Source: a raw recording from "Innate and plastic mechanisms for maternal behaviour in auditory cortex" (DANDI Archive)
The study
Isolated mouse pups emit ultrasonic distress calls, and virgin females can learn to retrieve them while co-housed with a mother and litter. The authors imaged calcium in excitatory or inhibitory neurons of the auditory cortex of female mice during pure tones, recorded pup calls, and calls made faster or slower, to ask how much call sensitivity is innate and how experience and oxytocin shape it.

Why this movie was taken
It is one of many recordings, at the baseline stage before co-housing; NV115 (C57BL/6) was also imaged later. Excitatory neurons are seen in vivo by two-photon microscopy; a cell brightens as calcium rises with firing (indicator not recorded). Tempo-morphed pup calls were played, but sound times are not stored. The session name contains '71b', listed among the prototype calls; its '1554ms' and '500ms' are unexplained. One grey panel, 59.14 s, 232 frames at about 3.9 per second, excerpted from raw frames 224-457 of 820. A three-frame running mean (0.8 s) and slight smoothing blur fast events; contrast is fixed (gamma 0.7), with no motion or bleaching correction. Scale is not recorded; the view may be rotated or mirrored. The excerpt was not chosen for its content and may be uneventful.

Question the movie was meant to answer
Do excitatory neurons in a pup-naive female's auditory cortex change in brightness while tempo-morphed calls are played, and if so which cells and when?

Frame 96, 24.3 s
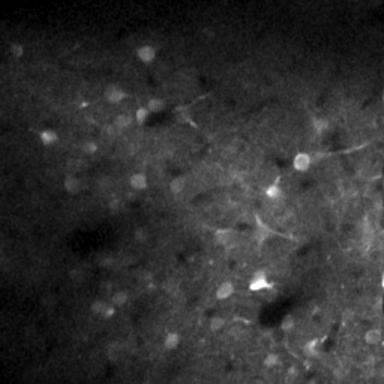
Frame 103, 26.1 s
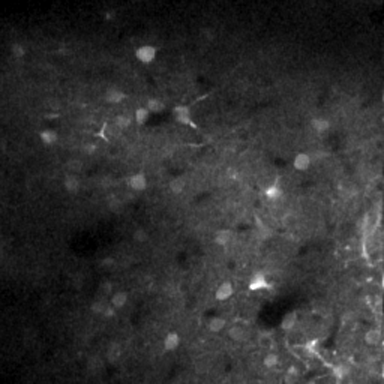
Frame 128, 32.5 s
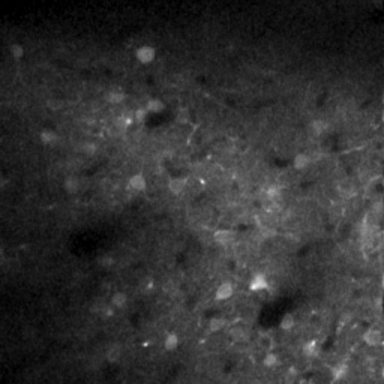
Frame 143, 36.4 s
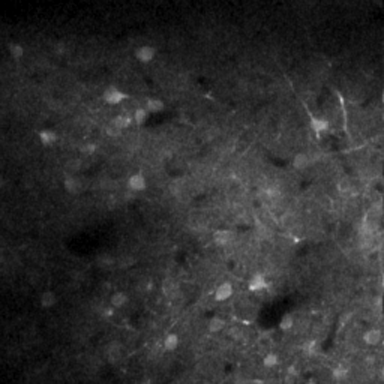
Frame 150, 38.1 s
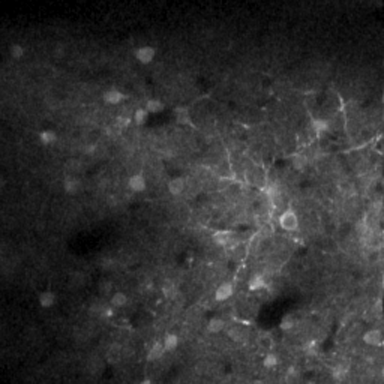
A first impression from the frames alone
One site lights in two exclusive forms: compact soma without arbor, then arbor without a sharp soma. Seen: at 21.2-28.7 s a compact, bright soma with one thick process lights twice, and no radiating arbor appears even at its peak. At 37-40 s a wide, partly beaded arbor converges on the same spot, but the soma there is only a diffuse haze. Known: if this were one cell with back-propagating spikes, strong somatic firing would be expected to light the proximal dendrites. Inference: either two neurons are stacked here, such as the in-plane cell plus the apical trunk and tuft of a deeper cell, or one neuron can have a whole-arbor dendritic event nearly uncoupled from its soma. The earlier notes treated the arbor's parent as probably this cell. The mismatch weakens that view and offers a more specific puzzle.

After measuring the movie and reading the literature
Two overlapping neurons mistaken for one
A spot that seemed to light either as a cell body or as a spray of branches most likely holds one neuron's body with branches of another neuron passing over or under it, because the same split appears in a second recording of the same field.

No z-stack exists, so ownership of the branches cannot be settled. What can be counted is one site in one mouse: two soma episodes and two arbor episodes over two movies, none showing both forms.

In the main movie the compact soma brightens at frames 83-122 by 0.38-0.46 of full scale, while four arbor branches stay within -0.015 to +0.031. At frames 147-156 those branches gain 0.10-0.14 and the soma's process 0.02. Main-movie drift is under 1 px.

The second baseline movie of the field, rec_15980703, is the independent test. There all six preset branch regions rise together at frames 104-109 while the process is unchanged (+0.004). The arbor match is partial (correlation 0.30) but peaks at zero displacement, and other times reach at most 0.19. Later, at frames 149-155, the compact soma and process light. The field had drifted about 4 px by then. At the matching alignment the soma's image correlates 0.96 with the main movie's, and the arbor's image is absent (slope 0.005).

The simplest account is superimposed neurons. Branches and a vertical trunk run beside the soma's outline, and the arbor is itself composite: its north-east branch and the trunk have events of their own (r = 0.84). A deeper cell's tuft is a plausible owner, but that is inference. The ring-like neighbour lights about 3 frames after most branches and fires again without most of them, so it is a weak candidate.

Some measurements go the other way. Two branches correlate weakly with the soma outside the arbor event (0.46 and 0.42; 0.19 and 0.27 detrended). The soma's disc rises a little in both arbor events (+0.065, +0.043), and about 6 px away the haze resembles a faint soma-like blob. These keep the one-neuron reading at about 5%. The word 'exclusive' also claims too much, since two sparse independent sources seldom coincide.

Could processing make it? Yes for the apparent single site: one two-photon plane lacks axial resolution, and cells above and below are projected onto it, as FISSA describes (PMC5823956). The 0.8 s running mean blurs onsets, which matters for the ring's lag but cannot remove a multi-second soma or arbor. The 59 s excerpts limit the count of events.

In V1 layer 5, almost all distal events also appear proximally, while many somatic events fail to reach the tuft (PMC6974354), so a soma without its branches is ordinary and an arbor without its soma is not. The dandiset record is silent on this and the paper could not be opened. Sound times are not stored. The first reader saw accurately and offered the likely explanation as one of two. It is a caution about mixed regions of interest at this spot, not new biology.

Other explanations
(1) One neuron with an arbor event nearly uncoupled from its soma, about 5%. For: shared spot; weak NW/NNW correlation with the soma. Against: needs dissociation both ways, 4 of 4 episodes, with an arbor containing a separately active subset; tuft events without proximal signal are rare in PMC6974354.
(2) The ring-like soma (289,222) owns part of the arbor, about 10% (overlaps with the two-neuron account; it only names the owner). For: it lights in the same episode in main and dimly with the arbor in the second movie. Against: half-rise at frame 150.8 versus 147.3-147.8 for the NW, NNW, N and SW branches, and its strong events at main 181-184 and second-movie 119-121 lack most of the arbor. Indicator kinetics could explain some lag.
(3) The pyramid-shaped soma (262,230) owns it, about 5% (likewise). It co-lights in the second movie; in main the arbor occurs without it, and its own event at 197-201 does not show the arbor.
(4) Motion, focus, clipping or display, under 2%. Main drift is under 1 px; the second movie does drift by about 4 px, but alignment strengthens the result.
(5) Chance non-overlap of two sparse sources explains the apparent exclusivity and is part of the preferred account.

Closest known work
Nearest opened: PMC5823956 (FISSA; passages). Same: the axially elongated point spread mixes neurites and sometimes somata of other cells into one region of interest. Differs: a demixing method, not this site. What is left as new is only the example itself.
PMC6974354 (opened, passages): in V1 layer 5, almost all distal events were found in proximal compartments, while at least 40% of somatic transients attenuate toward the tuft. It bears on the one-neuron rival; it differs in area and in following identified neurons across planes.
PMC8979587 (abstract only): some layer 2/3 branches fail to show calcium with back-propagating spikes; could explain a soma without some branches, not an arbor without its soma.
PMC5871355 (abstract only): demixing of overlapping neurons in microendoscopic data.

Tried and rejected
Looked for a sharp soma in the haze: at the soma's own position at most about a tenth of its usual strength, though a displaced blob matches at 0.16-0.22. Looked for the arbor at the soma peaks by template: within the null, and 0.005 after drift alignment in the second movie. My first second-movie arbor test was unaligned by about 4 px and so was not valid until a check repeated it. A count of bright neurite pixels round the soma was not decisive (0.154 in the arbor event, null up to 0.121). Neighbouring somata as owners: not convincing. rec_15980713: plane differs; a bright soma there lights several dendrites, so a soma can light its dendrites in this preparation, but its identity is unknown. Not possible: raw unsmoothed traces, event-triggered averages (too few events), z-stack.

